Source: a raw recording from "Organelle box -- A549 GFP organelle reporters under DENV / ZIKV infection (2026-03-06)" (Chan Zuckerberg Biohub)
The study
Live A549 human lung adenocarcinoma cells, each well carrying one GFP-tagged organelle marker, were imaged in 3D every 6 h on a spinning-disk confocal under four conditions: two uninfected replicate wells, Dengue virus and Zika virus. With this marker there are 18 uninfected, 9 Dengue and 8 Zika fields.

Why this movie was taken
It is one control field for comparison with infected wells, not chosen for any event. Left: GFP-tagged MAP4, a marker for microtubules. Right: label-free phase, one plane, of the same field. There are only 4 frames, at 0, 6, 12 and 18 h after the first; filming began a few hours after virus was added to the infected wells. Scale 0.353 µm per pixel. GFP is a maximum projection that may not span the cells' whole depth, reduced in size and shown with gamma 0.7 and fixed contrast; the brightest parts can saturate. Bleaching, drift and focus were not corrected. Cells can move, divide or detach unseen between frames. Machine-predicted nucleus and membrane channels are not shown.

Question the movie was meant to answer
Without virus, what do the MAP4 signal and the cells' number, shape and position look like over 18 h, and does anything change?

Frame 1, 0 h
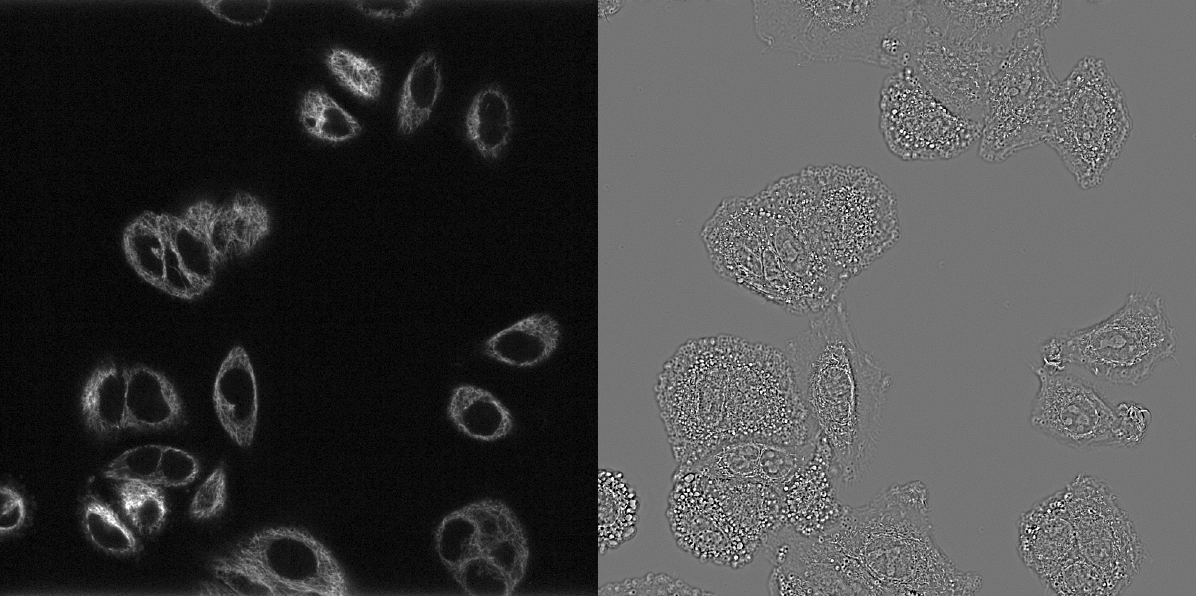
These are A549 cells, lung carcinoma epithelium, without virus. Their microtubules, tubulin polymers that grow and shrink within minutes, carry vesicles, position organelles and form the spindle at division. MAP4 binds along the microtubule lattice and stabilizes it, so the GFP reports polymer plus any unbound MAP4. In other work, flaviviruses such as Zika rearrange microtubules around their replication sites. This control asks how much the network and the cells change over 18 h without that pressure.

At the start, the cells appear to be in interphase: MAP4 filaments form dense meshes and bundles around dark nuclei, which exclude the marker, and no spindle or rounded mitotic cell is evident. Cells sit singly or in small islands with open substrate between them, so they have room to spread and migrate. Several bodies hold two or more nuclear voids separated by thin MAP4 strands; some are probably binucleate or multinucleate, though tightly apposed neighbours could look similar. Brightness varies between cells, probably through differing MAP4 levels, cell thickness or microtubule density. Phase shows granule-rich cytoplasm in many cells and broad, thin margins reaching beyond the MAP4 signal; the projection may miss microtubules there, so their absence cannot be inferred.

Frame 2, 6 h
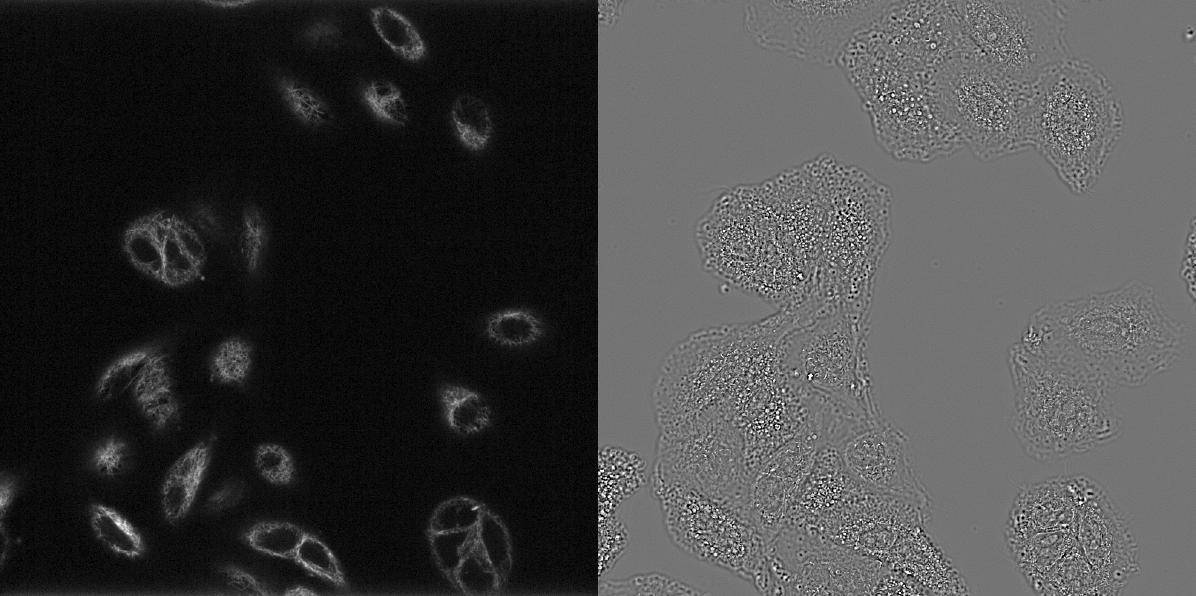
The uninfected cells have spread and closed ranks while keeping an interphase microtubule network. In phase, cell cover rises from about 40% to 45% of the field, and the central island and the one below it, almost separate at 0 h, now join through flattened cells into one continuous sheet. The pair of cells to their right has broadened, with wide thin margins. Actin-driven protrusion and new cell-cell adhesion probably drive this, with microtubules remodelling to follow; division may add cells, but no spindle or rounded mitotic cell is visible.

MAP4 still marks filaments, though many profiles are smaller and dimmer, and mesh now covers areas where a nuclear void would be expected. One forms a radiating star, yet phase shows flat cells there, arguing against a mitotic aster. A higher optical slice through the cell tops explains this better than microtubule loss; bleaching is an unlikely cause, since three other uninfected fields brightened over the same 6 h. The central and lower-right multi-void bodies persist. At lower right, sharp phase lines run along some MAP4 strands between the four voids, which favours tightly held neighbours over one multinucleate cell without proving it. A bright MAP4 bar about 3 µm long beside one strand could be a midbody or its remnant from an unseen division, but this is a guess.

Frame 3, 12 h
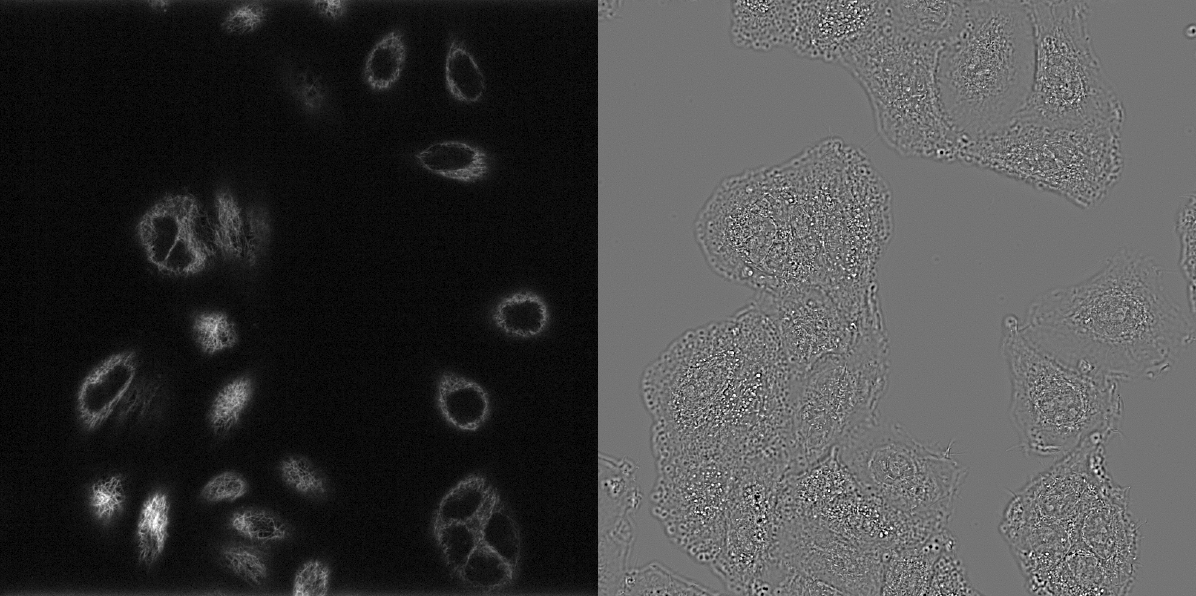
The uninfected cells are rearranging while staying attached, and their microtubules still look like interphase networks. In the upper island, phase shows neighbours changing shape and position: one is now stretched along the lower edge, and another has a smooth, rounded outline but remains flat. The large multi-void body at lower right has extended upward to touch the pair above it. Actin-based crawling with junction remodelling probably drives this, the microtubules reorganizing as shapes change.

In the lower sheet, MAP4 mesh lies directly over oval nuclei visible in phase, strengthening the view that the optical section cuts across the tops of these cells, whereas clear rings elsewhere pass around nuclei. A radiating array remains near its earlier place; if it is the same cell, 6 h is too long for normal mitosis, so it is probably interphase microtubules, perhaps near the centrosome. The multi-void bodies persist, and no spindle is evident, though division between frames could be missed.

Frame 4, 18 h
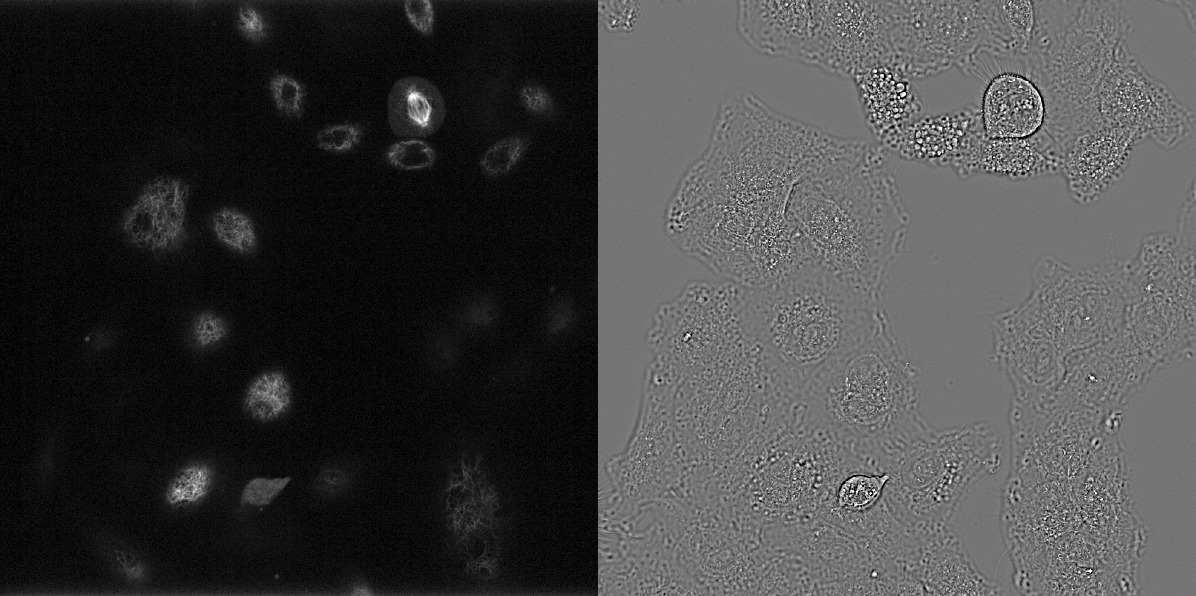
One uninfected cell in the upper island has entered mitosis. It has rounded to about 20 µm across, with thin retraction fibres in phase, and its MAP4 has left the interphase mesh for a bright, compact spindle about 12-14 µm long within a diffuse haze of unbound protein. The focused, two-ended shape suggests metaphase, though chromosomes are unlabelled. It may be the smooth-edged cell seen nearby at 12 h, but a 6 h gap prevents tracing it. Next to it the island has opened a gap: several cells bordering it have contracted and become coarsely granular, yet keep MAP4 filaments. Stress is possible; crowding is less likely beside open substrate.

A small, shrunken cell with a pointed tail, about 17 by 9 µm, now lies on the lower sheet. Its MAP4 is diffuse, without filaments, so its microtubules have probably disassembled, as they can early in apoptosis [PMC5713361]; it is likely dying or being extruded. A mitotic cell sliced away from its spindle could also look diffuse, but this one is much smaller.

Elsewhere spreading is at its greatest: cell cover has risen from about half the field to nearly two thirds, the central island now touches the upper one, and the right-hand cells have joined into a strip. Their faint, blurred MAP4 probably reflects thin cells lying below the imaged section, which also makes the lower-right voids hard to resolve.

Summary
A549 cells use microtubules to organize transport and organelles during interphase, then rebuild them into a spindle for division. At 0 h, GFP-MAP4 marked dense interphase meshes around dark nuclei in single cells and small islands. By 6 h the cells had spread, and the central and lower islands had joined; actin-driven protrusion and adhesion probably did this while microtubules remodelled to fit. At 12 h neighbours were changing shape and position while staying attached, and the multi-void body at lower right had reached the pair above it. At 18 h the cells covered nearly two thirds of the field, up from about 40% at 0 h, and one round cell in the upper island held a compact bipolar spindle, probably at metaphase, with unbound MAP4 around it. Beside it a gap had opened, and several bordering cells had contracted but kept filaments. On the lower sheet, a small shrunken cell had only diffuse MAP4 and was probably dying or being extruded. Fainter MAP4 elsewhere probably reflects the imaged depth more than microtubule loss.

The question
The movie answers this partly. Without virus, most cells with resolvable MAP4 keep a filamentous interphase network in all four frames, while 6, 12 and 18 h show spreading, joining and rearrangement. Three other uninfected fields also gained cover and contained dividing cells. The 18 h frame shows that a spindle, cell shrinkage with diffuse MAP4, and contraction can all occur without infection, so none is specific to virus. Phase suggests more cells by 18 h, but division, migration across the field edge and spreading cannot be separated, so I give no count. MAP4 amount is not answered: signal fell here but rose in those three fields, one from the same well, so bleaching is an unlikely main cause. Meshes over nuclei at 6 and 12 h and blurred cells at 18 h point to changed sampling depth, making this field a poor brightness baseline.

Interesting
1. The lower-right body keeps four nuclear voids separated by MAP4 strands from 0 to 12 h. It could be a multinucleate cell from failed cytokinesis or cell fusion, or a tight cluster; phase lines along some strands at 6 h favour a cluster. Persistence is clear; its identity is uncertain. Membrane and DNA labelling with full-depth stacks would decide.

2. Granularity seems to follow cell shape: lower-sheet cells look smoother as they spread, while contracted upper-island cells are coarsely granular at 18 h. Taller cells may pack organelles more densely, or vacuoles, lipid droplets or lamellar bodies may accumulate under stress. The contrast between the two groups at 18 h is clear, but the smoothing over time is weak evidence: phase texture within cells roughly halved here and stayed nearly steady in three other uninfected fields, so the phase plane may have shifted. Cell-height measurements with lipid and lysosome dyes could separate these.

3. The shrunken cell has diffuse MAP4 while nearby cells retain filaments. Microtubules may have disassembled during death, or MAP4 may have been released or cleaved. Diffuse signal is clear; death is probable, and in another uninfected field a round body with diffuse MAP4 at 0 h was replaced nearby by a blebbed body at 6 h. Imaging every few minutes with a tubulin label, a caspase reporter and a membrane-permeability dye would show the order.

